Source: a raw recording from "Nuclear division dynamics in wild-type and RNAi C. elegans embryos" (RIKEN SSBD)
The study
A collection of 3D time-lapse DIC recordings of early C. elegans embryos, either wild type or with one gene silenced by RNAi, made to measure nuclear division dynamics.

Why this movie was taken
It is one of the wild-type (N2) recordings in the collection, with no gene silenced; it was not chosen for what it shows and may be uneventful. Imaging is label-free DIC, so there are no fluorescent markers and grey levels do not report any particular molecule. The six panels are six focal planes of the same embryo, 3.5 µm apart, in reading order (top row left to right, then bottom row); a nucleus can pass from one panel to the next. Scale is 0.158 µm per pixel. There are 180 frames, 40 s apart, from 0 to 119.3 min; time since fertilisation is not recorded. Anterior is not marked. Each frame was shrunk and divided by its median brightness, so changes in overall brightness are not meaningful. Six frames are missing and appear black; these are not biological events. Structures lying between or outside the six planes may not be seen.

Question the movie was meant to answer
When and where do nuclei divide in an early wild-type embryo, and how do their number and positions change over the recording?

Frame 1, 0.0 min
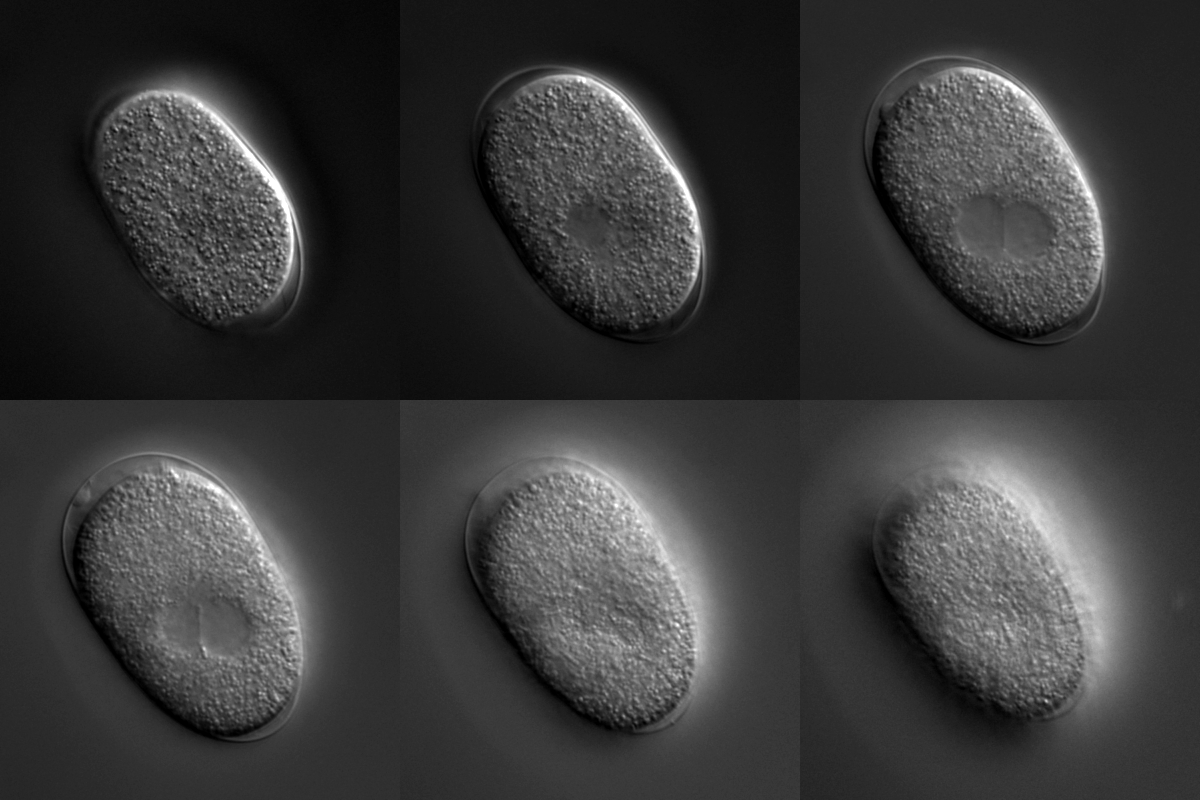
This is a one-cell *C. elegans* embryo, a zygote inside its eggshell, with yolk granules and other organelles filling the cytoplasm. In DIC, nuclei stand out as smooth discs because they exclude those granules. From other work, the sperm's centrosomes set up cell polarity and nucleate microtubules that draw the egg and sperm pronuclei together. Dynein-driven forces then centre the pair and rotate it so the spindle forms along the long axis. PAR proteins bias cortical pulling, displacing the spindle posteriorly so that division gives a larger AB and a smaller P1 cell, whose descendants divide on different schedules. With no gene silenced, this recording provides a baseline for the timing and position of those divisions.

The zygote has finished pronuclear migration but not entered visible mitosis: two similar-sized pronuclei press together along a flat interface in the middle planes, both still with clear outlines, and no furrow cuts the cell. The pair sits slightly off centre, toward what is probably the posterior, since pronuclei normally meet there, so centration may be under way. Centrosomes normally sit at the ends of the interface, which here lies oblique to the long axis, so rotation is probably incomplete; the centrosomes themselves cannot be resolved with confidence.

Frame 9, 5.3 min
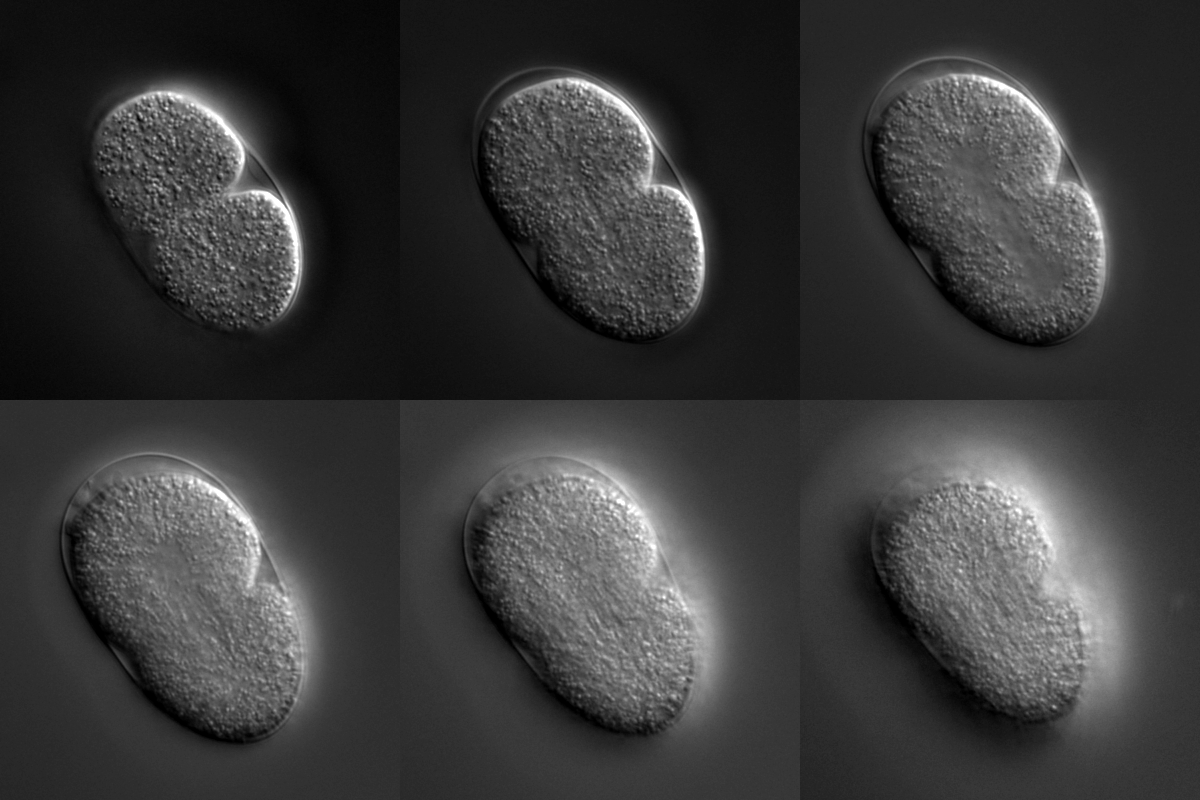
The zygote has gone through mitosis and is now in cytokinesis, splitting into what will probably be AB and P1. The joined pronuclei moved toward the cell centre by 0.7 min, and their outlines were gone by 2.0 min, so their envelopes broke down and the parental chromosomes could share one spindle. Chromosomes are not resolved, but by 4.7 min granule-poor zones lie apart along the long axis with granules radiating around them, as expected of separating spindle poles and their asters. Anaphase therefore probably began between about 3.3 and 4.7 min.

The cortex responded quickly: a slight indentation at 4.7 min is a deep cleft at 5.3 min, with a shallower one opposite. Such lopsided furrowing is normal in this zygote; actomyosin contracts where midzone and astral signals specify the furrow. The furrow lies slightly toward the end where the pronuclei met, leaving that cell smaller, which supports the earlier posterior assignment. The two halves remain connected, and no daughter nucleus has clearly re-formed.

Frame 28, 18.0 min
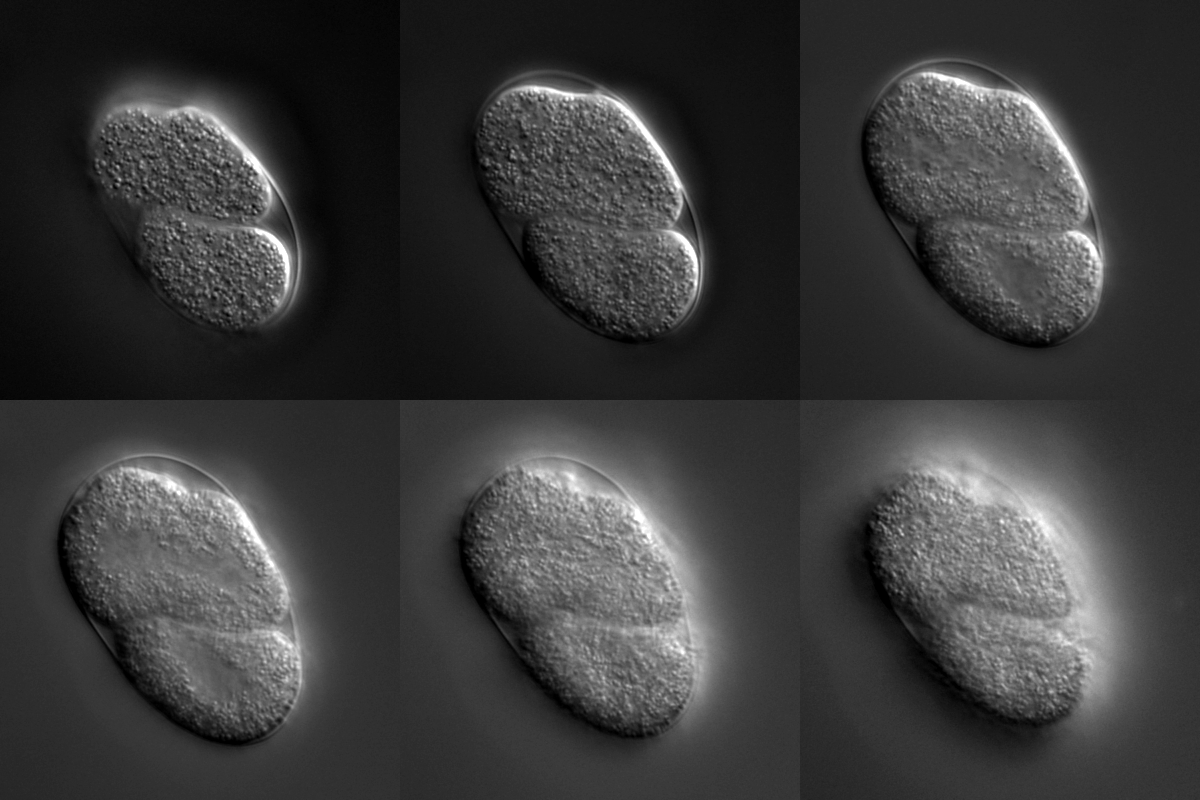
The embryo has completed its first division and entered the second, with AB about two minutes ahead of P1. After the furrow separated the daughters, their nuclei re-formed as small discs by 9.3 min and grew through 14.0 min, as envelopes rebuilt and imported material during a short interphase. In early blastomeres, S phase runs almost directly into mitosis.

By 16.0 min AB's nucleus was losing its outline while P1's stayed crisp, so AB probably broke down its envelope first. Elsewhere, this lag reflects PAR-dependent enrichment of mitotic activators in AB and slower, checkpoint-sensitive replication in P1. AB now has a granule-poor zone stretched across the embryo, and its outer cortex is indenting, so it is probably in anaphase with furrowing starting.

P1's nucleus shifted toward the AB contact between 12.0 and 16.0 min, consistent with its centrosome–nucleus complex centring and rotating. Its round outline is now gone, leaving a clear zone elongated roughly along the long axis, probably its forming spindle.

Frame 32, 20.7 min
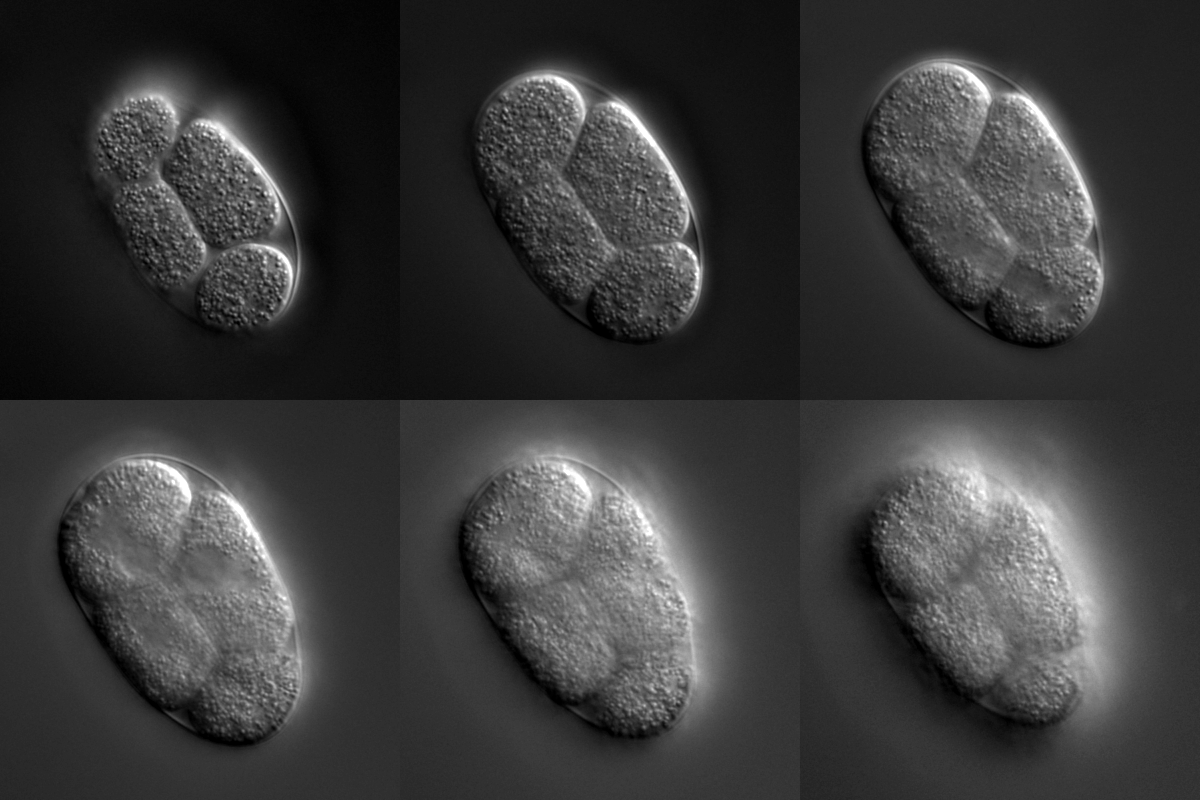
The embryo has reached four cells, and its second embryonic axis is now visible. AB's furrow cut deeply inward from its outer cortex by 18.7 min and had almost separated ABa from ABp by 19.3 min. As AB divided, its daughters skewed: ABp slid posteriorly along one side of the shell while P1 stretched and curved forward along the other. AB's spindle lay across a space too narrow for it, so shell confinement, probably with cortical flows, tilted the division.

P1 was still undivided at 19.3 min but by 20.7 min had split into a larger EMS and a smaller posterior P2, preserving AB's lead of about two minutes. The unequal sizes fit PAR-dependent spindle displacement. ABp now marks dorsal and EMS ventral, and ABp touches P2, the contact through which, in other work, Notch signalling makes ABp different from ABa. Granule-poor zones lie in the daughters, but crisp nuclear outlines have not yet returned.

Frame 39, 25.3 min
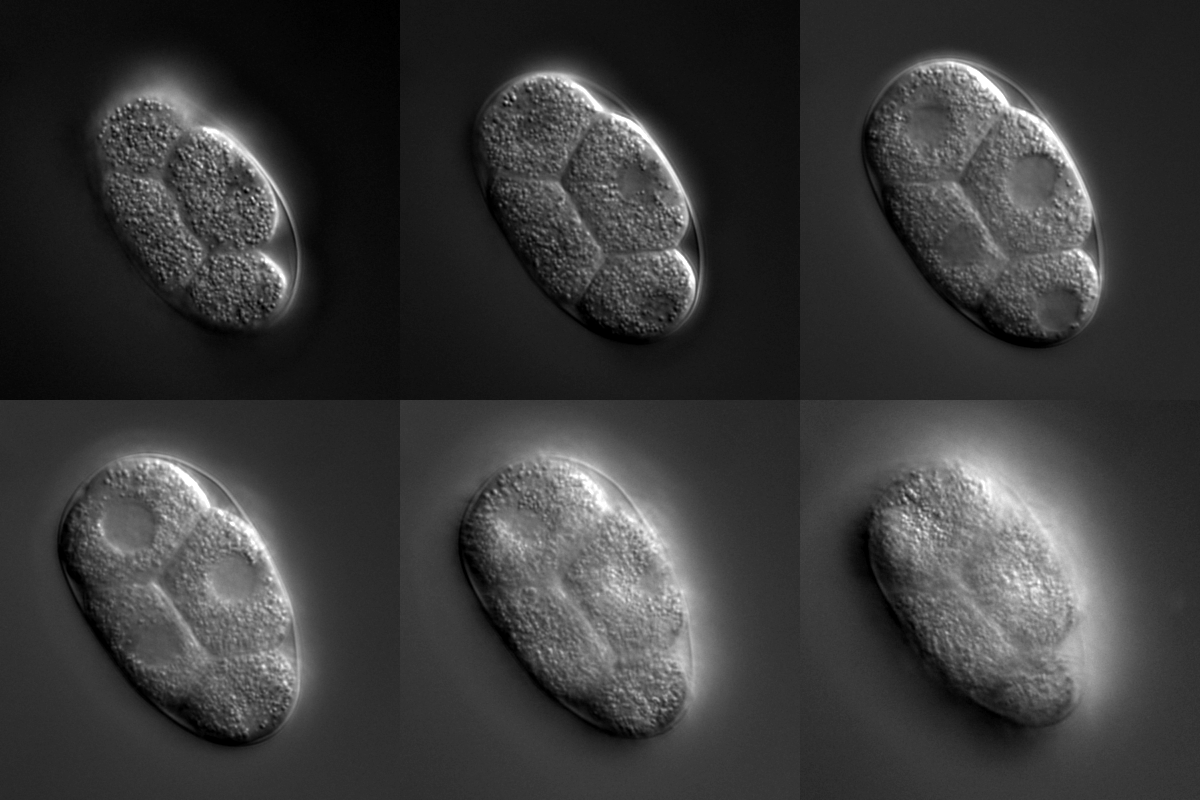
All four cells are now in interphase, and each has rebuilt a nucleus. At 20.7–22.0 min ABa, ABp and P2 held mainly soft granule-poor zones. By 23.3 min ABa and ABp already have round nuclear discs, while the deeper part of EMS's zone is still diffuse; by 24.7 min nuclei stand out in all four cells. Envelopes have therefore resealed around the separated chromosomes, and nuclear import is probably swelling them during S phase. The AB daughters rebuilt ahead of EMS, as expected from their two-minute head start, although missing frames keep the exact lag uncertain. The clearest, largest discs are in ABa and ABp, while P2's is smaller, fitting its smaller size.

The cells have also settled against one another: rounded surfaces and clefts gave way to straighter, tighter contacts, including a sharp ABa–EMS boundary. Cortical tension probably fell after cytokinesis, letting adhesion, cadherin-based in other work, widen contacts within the shell. The ABp–EMS contact keeps ABa away from P2, so only ABp and EMS can receive P2's contact-dependent signals.

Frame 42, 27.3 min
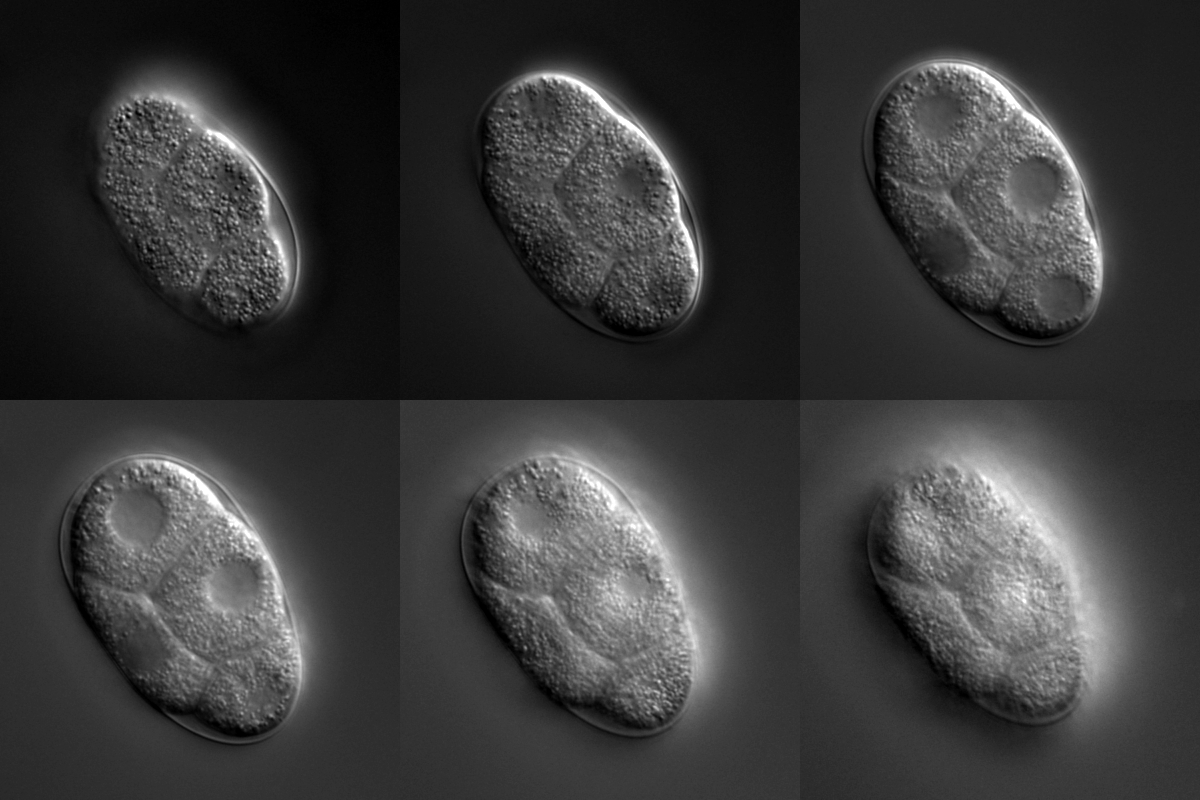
All four cells remain in interphase, with intact nuclei and no new furrow. ABa's and ABp's nuclei are large and crisp, and ABp's now reaches farther into the plane beneath it, where only a smaller, fainter part showed at 25.3 min. This fits continued nuclear import and swelling, although the nucleus may also have shifted in depth. Their cells are probably replicating DNA or nearing prophase.

The larger change is mechanical: the blastomeres are shifting together. ABa, EMS and P2 have drawn away from the ventral shell, opening a fluid-filled gap from 26.0 min onward. The dorsal ABp–P2 cleft shallows and moves forward, while a ventral notch opens between EMS and P2, so P2 is turning slightly dorsally. Adhesion probably holds the cells together as cortical tension repositions them; slight rolling inside the shell is an alternative. The ABp–EMS contact persists.

EMS's nucleus moves about 2.5 µm away from ABp, almost straight toward the ventral cortex, in two minutes. Its centrosomes may be drawing it, although cell movement could contribute.

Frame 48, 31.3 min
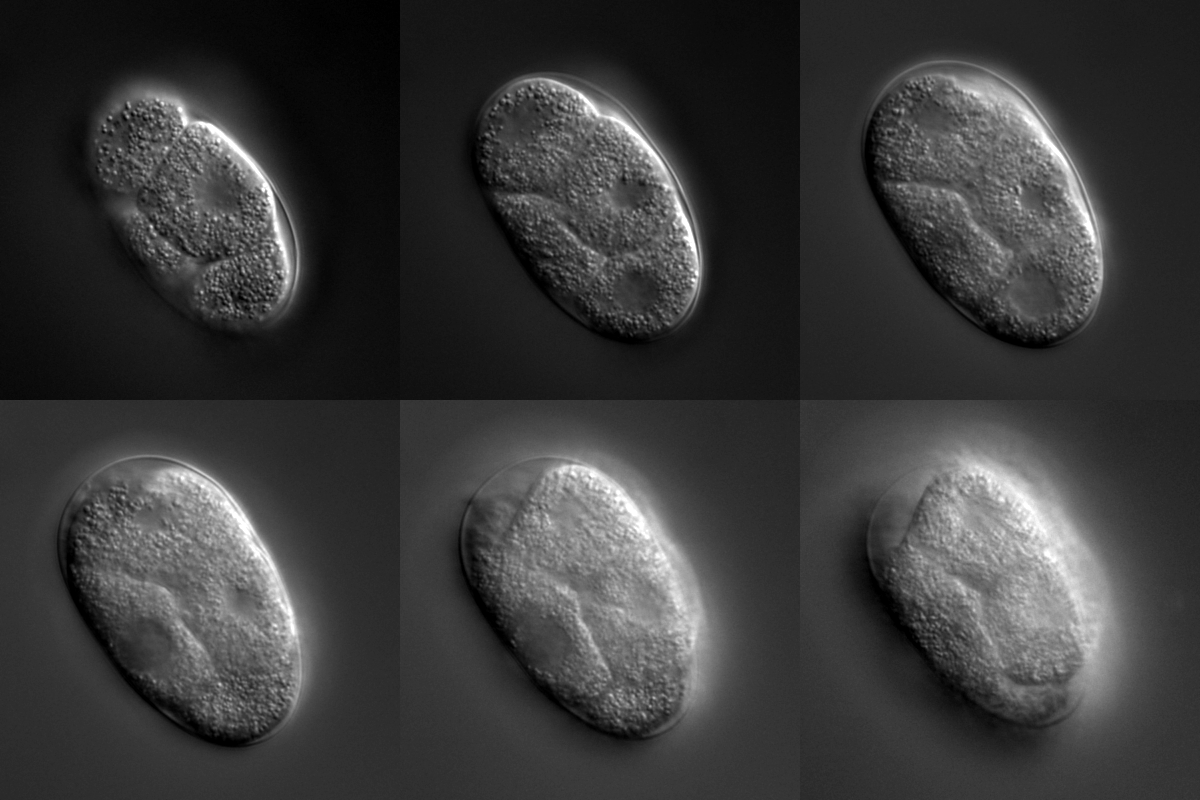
ABa and ABp have entered mitosis nearly together, while EMS and P2 remain in interphase or prophase, so the AB lineage keeps its lead. ABa's and ABp's nuclei are still large at 28.0 min, soften by 28.7–29.3 min and leave only small granule-poor zones by 30.0 min, as expected after envelope breakdown. EMS and P2 still hold broad nuclear discs.

At 31.3 min clear zones in the AB cells extend into shallow planes, and ABa also has one in the deepest planes. Both spindles therefore probably run largely through the depth, the future left–right axis, and are near anaphase. Furrows would then lie nearly parallel to the focal planes, so completed cytokinesis cannot be confirmed.

From 30.7 min the cells move abruptly: the shallow ABa–ABp cleft deepens, while ABa's deep part leaves the anterior–ventral shell. This opposite skew fits the chiral cortical flows known to tilt these divisions and break left–right symmetry, although whole-embryo rolling may contribute.

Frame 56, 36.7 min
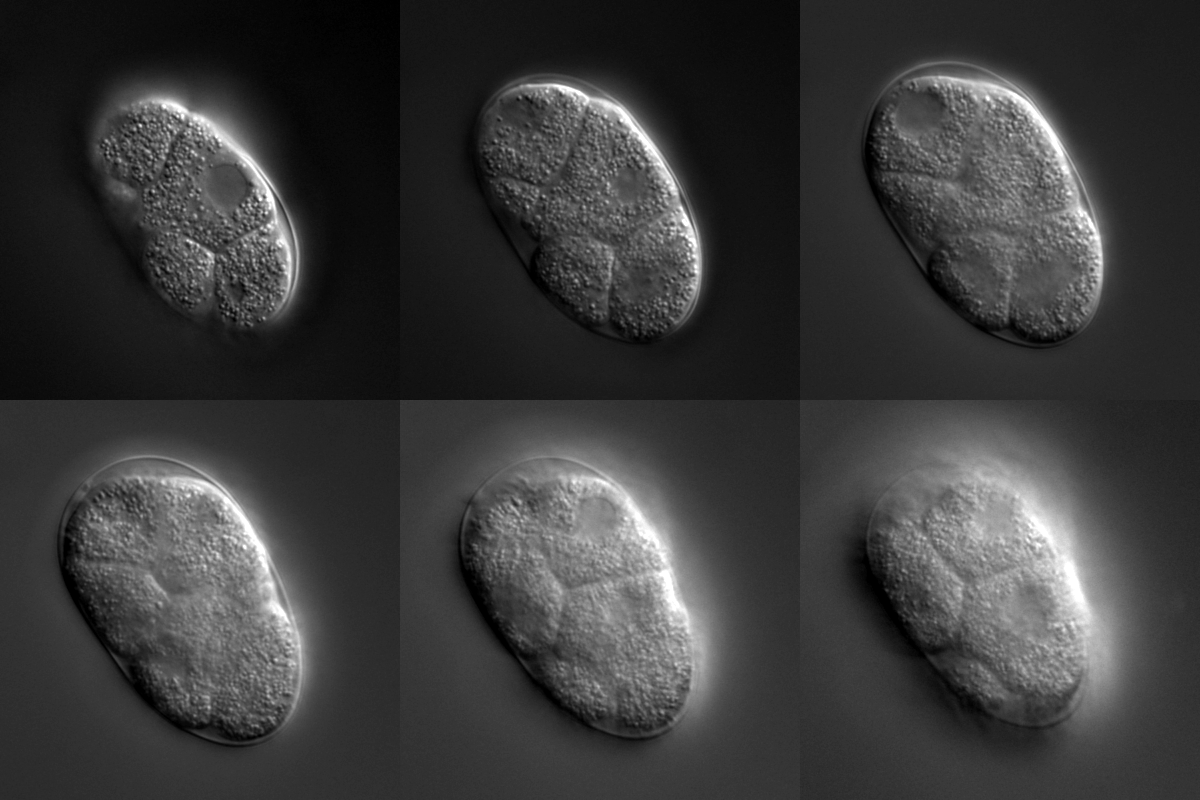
The embryo has probably reached seven cells: the AB cells and then EMS have divided, and P2 is entering mitosis. By 36.7 min four nuclei occupy separate depths, a shallow and a deep one from each of ABa and ABp. This confirms the through-depth spindles inferred earlier. The shallow daughters are probably ABal and ABpl, because they lie farther anterior than the deeper pair, the usual skew. ABpl's nucleus sharpens from a soft patch at 34.7 min to a crisp disc by 36.0 min as its envelope reseals and import swells it.

EMS loses its nuclear outline by 33.3 min. A rounded posterior cell stands out by 34.7 min, and a new wall separates it from P2 by 36.0 min; it is probably E, with MS anterior and deeper. Elsewhere, Wnt and Src signals from P2 orient this division and specify E.

P2's disc, still distinct at 34.7 min, then blurs into a broad clear zone without a furrow, extending the AB–EMS–P2 order. The deep ABa–ABp cleft closes as the cells flatten together after cytokinesis.

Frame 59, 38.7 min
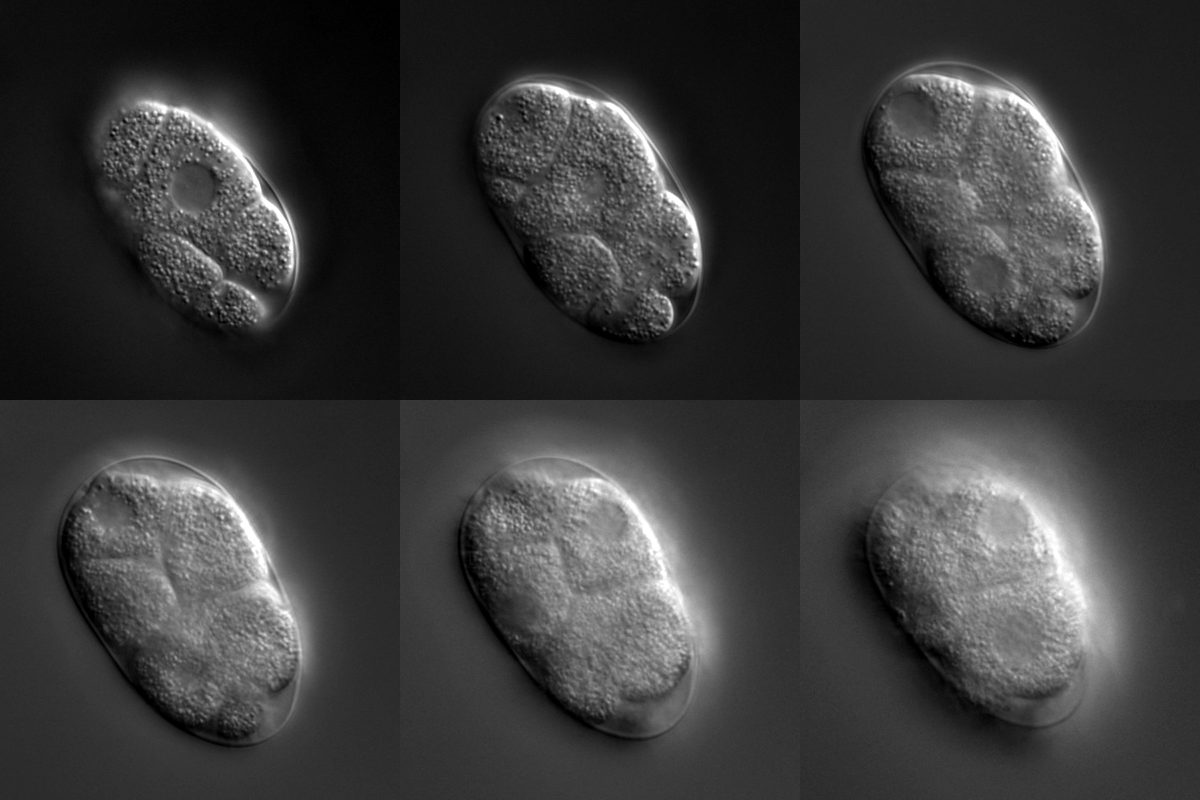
P2 has now entered cytokinesis, completing the AB–EMS–P2 order and taking the embryo from seven cells toward eight. P2 is still unfurrowed at 37.3 min, its posterior surface indents by 38.0 min, and by 38.7 min a deep cleft separates a larger dorsal lobe, probably C, from a smaller one, probably P3. Complete separation cannot be confirmed. The unequal sizes fit continued germline asymmetry. The small lobe lies ventrally beside E, consistent with the polarity reversal known in P2, in which contact with EMS or its daughters helps place the germline daughter on that side.

E's nucleus changes from a soft area to a distinct disc by 38.0 min, so its envelope has resealed and E is in interphase. ABpr's nucleus also becomes broader, consistent with swelling during S phase. ABpl's nucleus moves about 5 µm in two minutes, from near the dorsal cortex toward the ventral and anterior side, as the ABal–ABpl boundary shifts forward. ABpl itself is therefore probably beginning the ventral movement that, in other work, follows ABp's division by 5–7 minutes during left–right symmetry breaking (PMC6776615); centrosome-led centring may contribute.

